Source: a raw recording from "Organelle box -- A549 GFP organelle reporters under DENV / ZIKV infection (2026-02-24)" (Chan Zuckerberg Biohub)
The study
Live A549 human lung adenocarcinoma cells, each well carrying one GFP-tagged organelle marker, were imaged in 3D every 6 h on a spinning-disk confocal under four conditions: two uninfected replicate wells, Dengue virus and Zika virus.

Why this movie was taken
It is one field of an uninfected control well (B4), from a systematic collection comparing organelle markers with and without infection; it was not chosen for any event. Left panel: GFP-tagged ATG101, a marker for autophagosome formation sites, as a maximum projection that may not span the whole cell depth (gamma 0.7, fixed contrast, reduced in size; brightest parts can saturate). Right panel: label-free phase of the same field, one plane. Scale 0.352 µm per pixel. Only 4 frames, at 0, 6, 12 and 18 h after the first; filming began a few hours after virus was added to the infected wells. Cells can move, divide or detach unseen between frames. No correction for bleaching, drift or focus was added. The virtual-stain channels are not shown, and fields of one well may overlap.

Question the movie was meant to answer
Without virus, how are the GFP-ATG101 signal and the cells arranged, and what, if anything, changes over 18 h, as a baseline for the infected wells?

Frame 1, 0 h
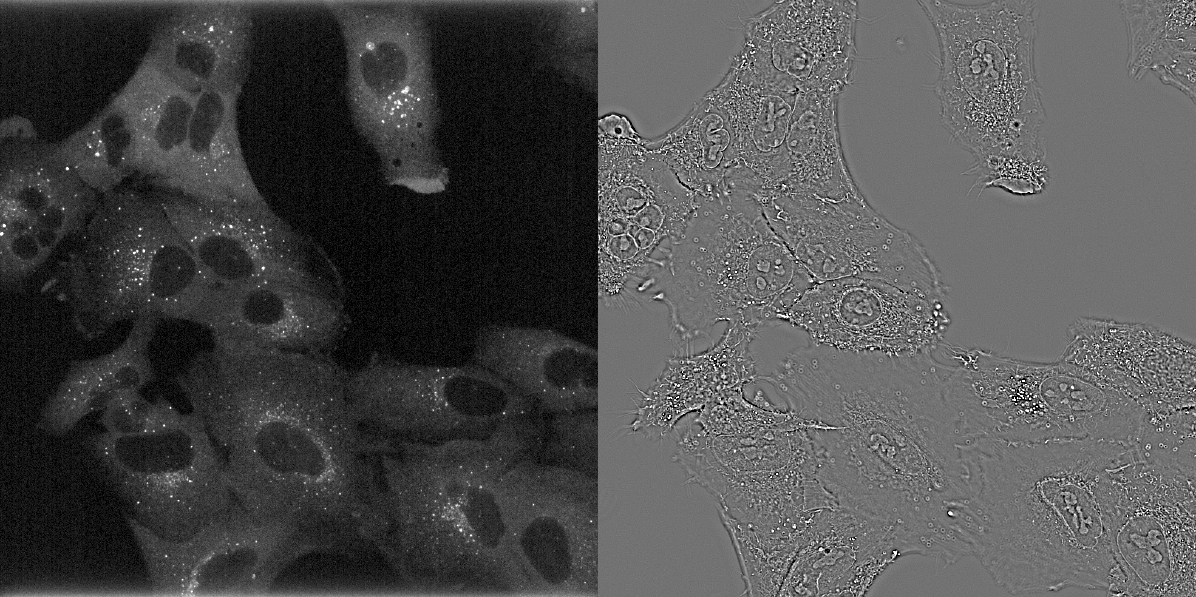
These A549 lung carcinoma cells run autophagy at a low housekeeping level, and GFP-ATG101 reports where they may be starting it. ATG101 pairs with ATG13 in the ULK1-FIP200 complex. From other work, mTORC1 restrains this complex in fed cells and leaves much of it in the cytosol; when released, it gathers at ER-associated sites and recruits the lipid kinase and ATG9 vesicles that build the phagophore. Flaviviruses remodel ER and engage autophagy, so this uninfected well shows how much the marker varies without virus.

At the start, the cells are spread in a sub-confluent sheet with open gaps, and their nuclei show clear nucleoli; none is obviously in mitosis. ATG101 fills the cytoplasm diffusely and is largely excluded from nuclei, as expected for a mainly cytosolic pool. Bright puncta gather beside many nuclei, often on one side, probably in the crowded centrosomal-Golgi region. Cells differ: the upper group has a brighter diffuse pool but fewer puncta than its neighbours, so expression and assembly need not track each other. One cell at the left edge has several rounded nuclear profiles, perhaps a multinucleate or lobulated nucleus. Some puncta may be initiation sites, but a single time point cannot exclude aggregates or autofluorescent lysosomes, nor measure flux.

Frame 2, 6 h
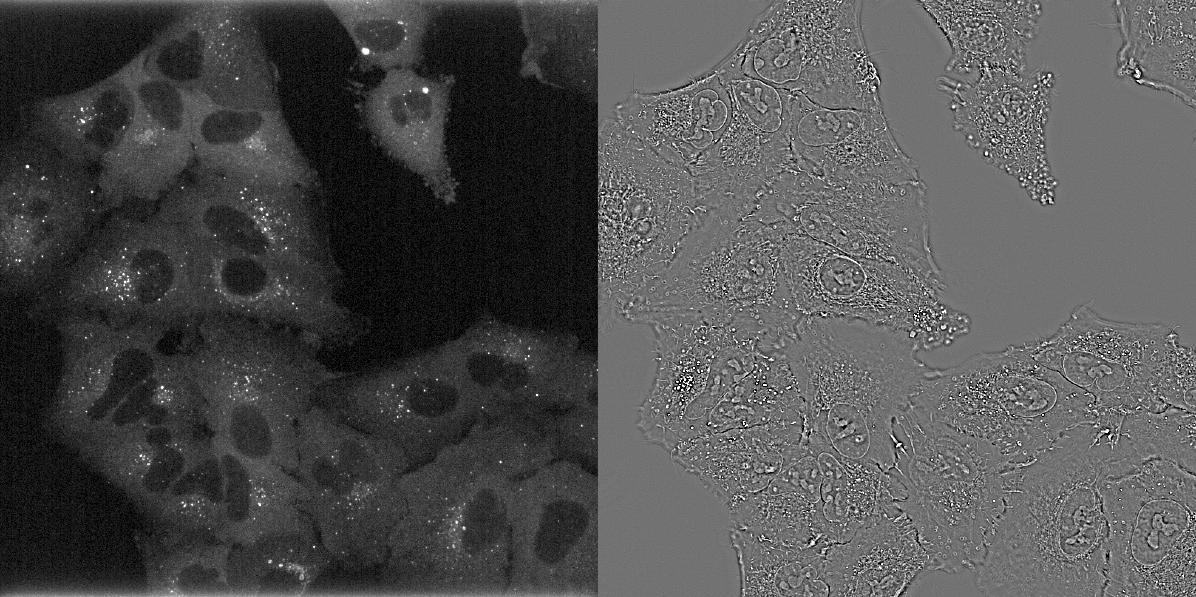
The cells keep ATG101 in much the same balance over 6 h, a dim cytosolic pool plus perinuclear puncta, while the sheet around them rearranges. Bright puncta do not rise as cells cover more of the field (about 70% to 75%); their density per covered area falls by about a fifth. In the three central cells, apparently the same ones, two clusters stay on the same side of the nucleus, while the third now curves around its nucleus. In other work, ULK1-complex puncta last only minutes, so these clusters are either replenished at a favoured site or made of longer-lived aggregates or lysosomes. The upper cells keep their brighter diffuse pool; the hazy patch beside one nucleus at 0 h is now matched by one beside its neighbour, perhaps Golgi-region membrane.

The lower-left cells have spread into most of the small gap below the central group, and more nuclei now crowd there, through unseen division, migration or both. The isolated upper cell, which held one large spot and a cluster of bright puncta, is replaced by two smaller cells, possibly daughters, each with one large bright spot and few other bright puncta; the lower has a blebbed, tapered edge. If they are daughters, the loss fits reports that autophagosome formation is repressed in mitosis [PMC7138195], a point still debated.

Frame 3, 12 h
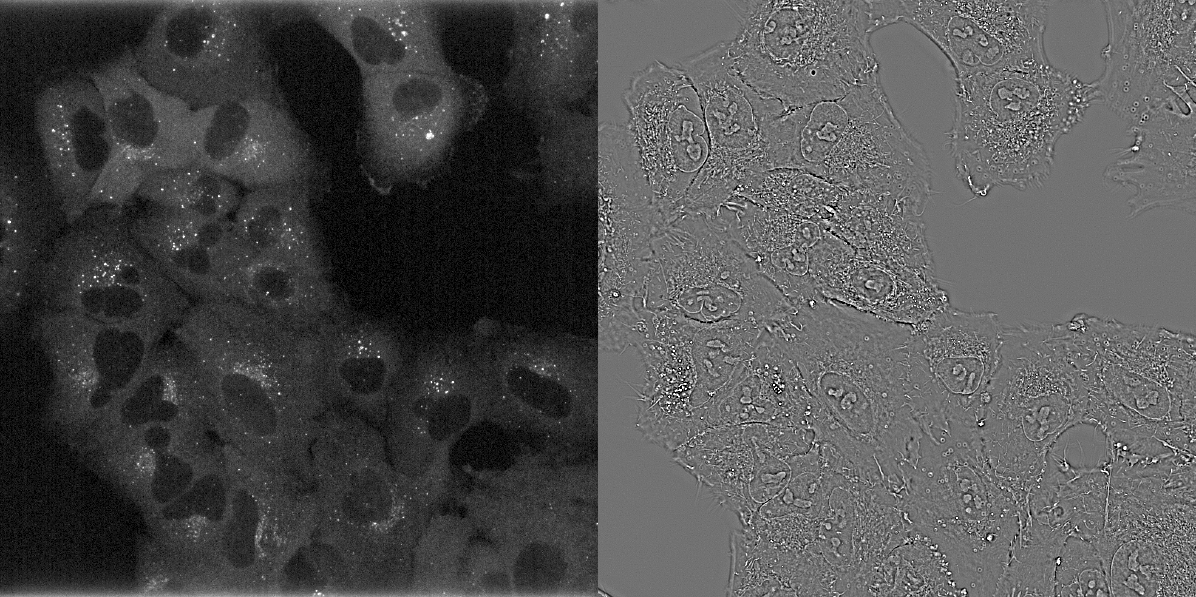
The uninfected cells keep ATG101 in the same overall pattern, with no field-wide shift from cytosol to puncta, while the sheet keeps remodelling. Central and lower-right cells have joined across the cleft between them, yet a rounded cell-free hole, about 20 µm across, has opened within the lower-right group, so contacts both form and yield. The central group now holds more, smaller nuclei, suggesting unseen division, though migration could contribute.

Two cells near the free edge carry compact ATG101 clusters on the side facing open space. If the clusters mark the centrosomal-Golgi region, this may reflect migratory polarity, but these cells cannot be matched securely to those at 6 h. A large neighbour has a hazy arc with fine puncta capping its nucleus, much as what is probably the same cell had at 0 h, so this arrangement can recur or persist for hours.

The tapered upper cell has spread and lost most of its blebs, consistent with recovery after division or detachment rather than death. Its large bright spot persists, favouring a long-lived aggregate or lysosome, whereas its presumed sister now carries a group of smaller puncta in place of one dominant spot.

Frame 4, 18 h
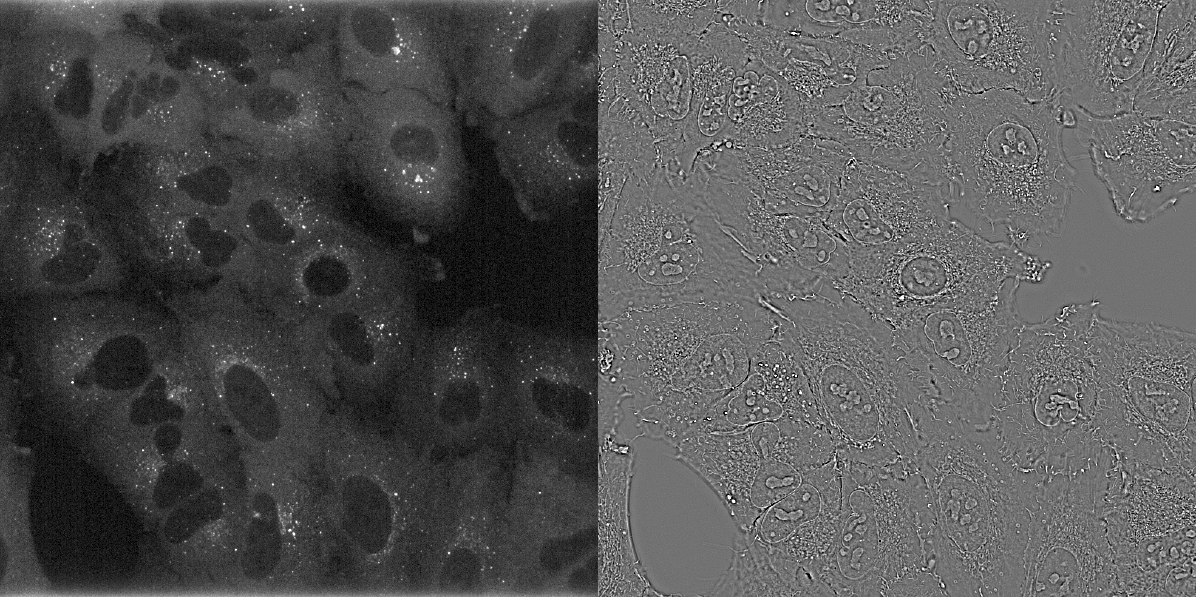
The uninfected cells close most of their remaining space between 12 and 18 h, while ATG101 keeps its cytosolic pool and perinuclear puncta. The upper cells have spread into contact with the main sheet, the hole in the lower-right group has sealed, and the lower-left gap has narrowed as a cell approaches from the far side. Cells now cover about 93% of the field. The upper group's diffuse pool is a little dimmer, perhaps through spreading or cell exchange, but still clearly exceeds that of the cells below.

The central cell with a round nucleus and perinuclear ATG101 rim has advanced about 20 µm since 12 h, still carrying a blebbed tip at its free end. The cluster of a likely edge neighbour has shifted around the nucleus yet still faces open space, modestly supporting migratory polarity. The once-tapered cell's bright spot is now several bright bodies, fitting changing lysosomes or clustered aggregates better than one inert aggregate.

In the upper-left group, a cluster of small rounded nuclear profiles lies where a cell with one smooth oval nucleus lay at 12 h. A failed or faulty mitosis could leave this, but a multinucleate cell may have moved in.

Thus crowding and migration rearrange this marker without a population-wide rise in puncta; autophagic flux remains unmeasured.

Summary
ATG101 belongs to the ULK1-FIP200 complex, which, in other work, starts autophagosomes when mTORC1 restraint is relieved. In these uninfected A549 cells it stays largely cytosolic and outside nuclei, with puncta concentrated beside many nuclei. At 0 h the cells form an open sheet, and the amount of diffuse marker and the number of puncta differ between neighbours. By 6 h the small gap between central and lower-left cells has mostly closed, and two smaller cells, possibly daughters, replace an isolated one, with far fewer bright puncta. At 12 h the central group holds more, smaller nuclei, and two edge cells carry clusters facing open space. By 18 h the upper cells have joined the sheet and most gaps have narrowed or closed. Throughout, ATG101 clusters shift around nuclei. The number of bright puncta in the field stays nearly level while cell cover rises from about 70% to 93%, so puncta per covered area fall by roughly 30%, mostly before 12 h. The pattern fits basal autophagy alongside growth and migration, but some puncta may be aggregates or lysosomes, and flux was not measured.

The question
This movie answers the question partly. All four frames show a cytosolic ATG101 pool, nuclear exclusion and mostly perinuclear puncta that vary from cell to cell. The clearest change is in the cells: comparing 0 h with 18 h, the sheet becomes more crowded and loses most of its open space. The typical diffuse signal above background is unchanged at 18 h, though it is more even across the sheet. Puncta become sparser per covered area here and in three other uninfected fields, so a fall in puncta density does not by itself indicate infection; growth, spreading or declining autophagy could cause it. Infected wells should therefore be compared at matched times and densities, per cell. One field with four frames cannot establish the rate of initiation, puncta lifetime, autophagic flux or variation between wells.

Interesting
1. The isolated upper cell at 0 h holds one large ATG101-bright spot and a cluster of about 20 bright puncta; the two small cells at 6 h each keep one large spot and few others, and both have several bright bodies at 18 h. If they are sisters, they may have shared old lysosomes or aggregates. In other cells an aggresome passes to only one daughter [PMC1750924], which argues against a single aggresome here. Confidence is low to moderate, since division was unseen. Imaging every few minutes with LAMP1 and p62 would test this.

2. Several cells on the left side show lobed or multiple nuclear profiles in every frame, without obvious death, and a new cluster of small profiles appears in the upper-left group at 18 h. This could reflect failed division or micronuclei in a cancer line, or overlapping cells. The irregular profiles are clear; their cause is not. DNA, lamin and membrane labels in 3D, with lineage tracking, would decide.

3. Phase-dense granules crowd one lower-right cell at 0 h and a lower-left cell at 6 h, and ATG101 puncta lie in the same perinuclear zones, without a clear granule-for-granule match. The granules may be lipid droplets or late lysosomes that share this crowded region with the puncta. Confidence is low, because a projection is compared with one plane. BODIPY and LysoTracker with matched optical sections would test it.

